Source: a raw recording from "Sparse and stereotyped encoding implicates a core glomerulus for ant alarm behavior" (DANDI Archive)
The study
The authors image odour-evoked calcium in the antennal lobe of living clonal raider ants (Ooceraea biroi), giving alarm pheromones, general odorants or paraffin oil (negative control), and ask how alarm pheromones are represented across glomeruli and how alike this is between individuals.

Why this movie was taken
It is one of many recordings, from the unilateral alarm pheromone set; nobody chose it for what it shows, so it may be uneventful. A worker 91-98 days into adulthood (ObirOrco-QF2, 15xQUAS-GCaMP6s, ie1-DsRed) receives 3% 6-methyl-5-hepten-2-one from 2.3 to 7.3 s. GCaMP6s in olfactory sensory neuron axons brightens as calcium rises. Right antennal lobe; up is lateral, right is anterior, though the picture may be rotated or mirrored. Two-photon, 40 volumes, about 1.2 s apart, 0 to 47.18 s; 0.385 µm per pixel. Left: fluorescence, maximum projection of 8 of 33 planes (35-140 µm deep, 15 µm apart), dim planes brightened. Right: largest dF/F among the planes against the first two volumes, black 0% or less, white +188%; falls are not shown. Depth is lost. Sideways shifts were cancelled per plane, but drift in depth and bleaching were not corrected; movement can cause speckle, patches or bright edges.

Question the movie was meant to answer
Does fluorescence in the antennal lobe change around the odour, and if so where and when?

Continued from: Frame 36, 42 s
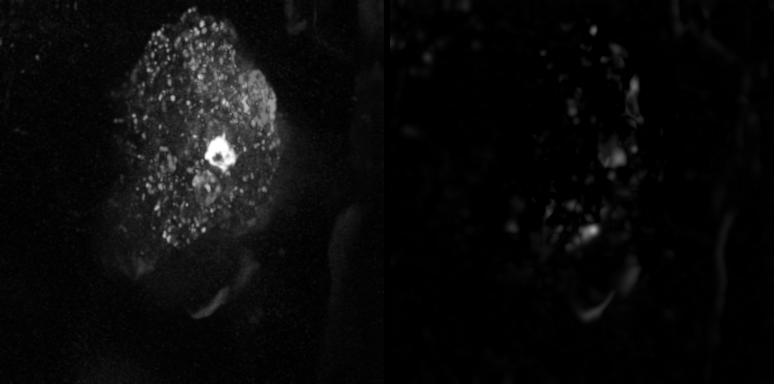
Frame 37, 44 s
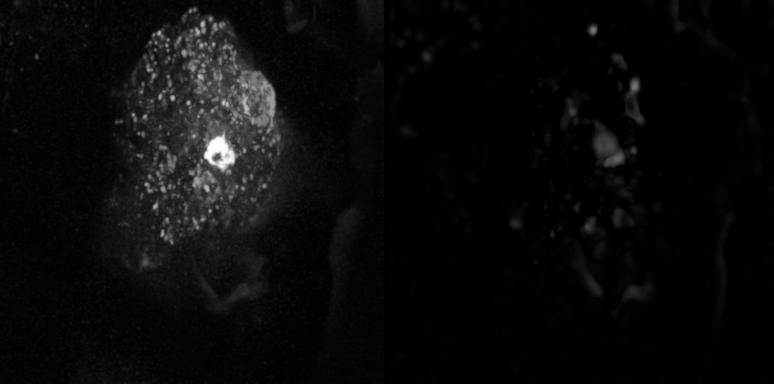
The brain probably swings back towards its 41 s position, and the sensory terminals show no convincing odour response about 36 s after the stimulus ended. The medial-edge spot that was the lobe's strongest signal at 42 s shrinks to weak fragments in one volume, faster than GCaMP6s would usually decay, while the curved medial tissue opens into branched streaks. This supports a change of section over a spontaneous burst there.

The central ring's lateral neighbour returns as a smooth, rounded patch with a slightly dimmer centre, as it did near rest at 28 and 41 s, while the ring's medial-anterior signal contracts to a wedge. The rounded patch overlaps the ring's lateral part in fluorescence, so "neighbour" may be misleading: it could be part of the ring or a glomerulus at another depth. Its glomerulus-like shape leaves modest terminal calcium possible, but its repeated loss and return still follow position. The large anterior glomerulus looks fuller, with only a thin edge signal.

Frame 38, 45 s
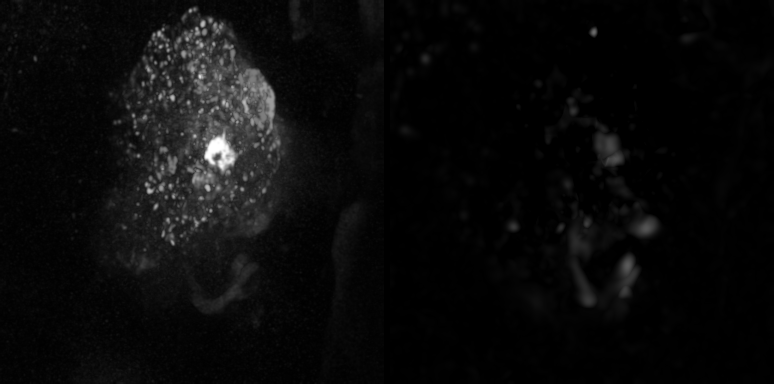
The brain probably moves still closer to its resting position, and the sensory terminals show no convincing odour response about 38 s after the stimulus ended. Within one volume the large anterior glomerulus loses the last of its edge signal and looks smooth in fluorescence. The long strip anterior to the lobe fades from the dF/F map, and the medial tissue forms a V with two clear arms.

A smooth, compact patch appears at the anterior-medial margin in the same step, where a faint bulge also becomes clearer in fluorescence. Axon terminals there could be active, but the patch's return alongside the rearranged medial tissue better fits dim neuropil re-entering the imaged planes.

The central ring's rounded lateral patch and medial-anterior wedge persist, only slightly reshaped. Their survival while the large glomerulus is back near baseline keeps modest sustained calcium possible, though a small local depth difference could still produce it in such bright neuropil.

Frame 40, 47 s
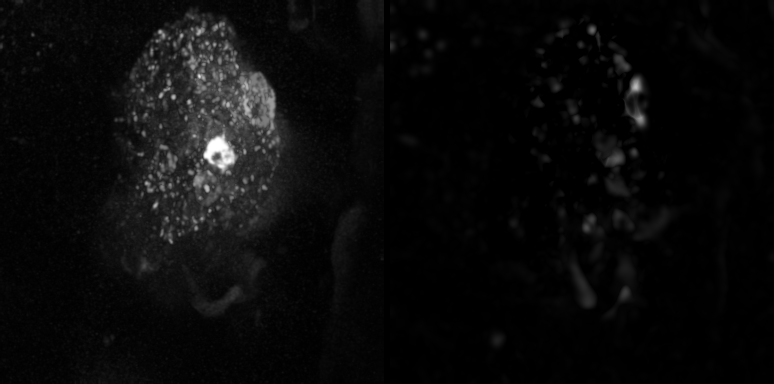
The brain probably rests for about one more volume and then shifts again as the recording ends, about 40 s after odour offset, with no convincing late burst in the sensory terminals. At 46 s the large anterior glomerulus stays at baseline and the medial tissue keeps its V, although the anterior-medial patch and the central ring's lateral patch have each lost nearly half their dF/F. By 47 s the glomerulus has regained two bright caps and a thin rim around a dark interior, while its fluorescence narrows and turns coarser. Speckle appears across the lobe, and the smooth anterior-medial patch gives way to a faint curved band. Simultaneous calcium entry would not reshape a glomerulus, so this is probably the familiar displaced position.

The central ring's medial-anterior wedge stays at 41–44% through the shift, while its lateral patch, already dimming at 46 s, fades further. The punctum at the lateral tip stays bright in both positions. Calcium and a lasting depth offset remain hard to tell apart in signals as steady as these.

Over the whole recording, the posterior-lateral patch, rising at 5 s, peaking at 6–8 s and fading by 16 s, remains the best candidate for odour-evoked input. Its return at nearly the same place and time in two other trials from this ant strengthens that reading, although without an oil-only trial a repeatable effect of the air pulse is not excluded, and weak responses elsewhere could be hidden.

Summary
Olfactory sensory neurons carry odour signals from the antenna into antennal-lobe glomeruli. Odour-driven spikes admit calcium into their terminals, triggering transmitter release and brightening GCaMP6s, so this recording reports input to the lobe. Before odour, the terminals were near baseline, with brief motion artefacts. One posterior-lateral patch, 5–6 µm across, appeared at about 5 s, peaked near 45% dF/F at 6–8 s, halved by about 11 s and faded to a trace by 16 s, as calcium entering and clearing from one glomerulus, or part of one, would. An anterior-medial patch also came and went, but later followed brain position. The central ring's anterior-medial side began to brighten at about 10 s, reached 40–50% by 16 s and stayed there in most later volumes, through lasting calcium or depth drift; its lateral part came and went with position. The brain jolted briefly at 8 s and, from 22 s, repeatedly, notably at 25–27, 33–34 and 39–40 s, producing speckle, bright rims and caps on the large anterior glomerulus. It returned part of the way at 28 and 41 s, came nearest to rest at 45–46 s, then shifted again at 47 s.

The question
Probably yes, in one place. Fluorescence changed most credibly in the posterior-lateral patch, from about 5 to 16 s. Nearly the same spot rose in the same volume in two other trials from this ant, one with this ketone and one with 4-methyl-3-heptanone, so chance is unlikely; no oil-only trial was compared, so an effect of the air pulse is not excluded. During the odour, most of the lobe, including the large anterior glomerulus, showed no clear, sustained rise. This fits earlier work in this species, in which the alarm pheromones tested activated only a few of about 500 glomeruli (PMC11265976), although small or unsampled responses could be missed. The anterior-medial signal at 4–7 s is doubtful because it recurred with movement. The ring's rise began 2–3 s after the odour and is undecided. The much larger changes at 25–27, 33–34 and 39–40 s are probably movement: rims surround a dark glomerular interior at 33 and 40 s, and patterns switch within one volume.

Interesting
The brain revisits a few positions: the pattern at 40 s almost copies 25–27 s, and 39 s almost copies 34 s. Muscle contractions or haemolymph pumping could drive this. I am confident of the recurrence, not the cause. Filming the mouthparts and body during imaging, with DsRed tracking motion if it labels suitable tissue, would test it.

The ketone might have aroused the ant and caused the large jolts, the first at 25 s. However, the first large jolts came at about 31 and 22 s in the other two trials from this ant, so they are not tightly locked to odour, and confidence is very low. Repeated, randomised ketone and paraffin-oil trials, scored for movement, would test this.

The central ring gained brightness late and kept it. Its fluorescence also rose slowly in this ant's other trial with the ketone but fell with 4-methyl-3-heptanone, and a second ant given the ketone showed a similar late, lasting rise near the lobe's centre. Prolonged firing or weak calcium clearance therefore deserves as much weight as local depth drift. Finer volumetric imaging with a calcium-independent label in the same axons, with ketone and with oil, would separate them.

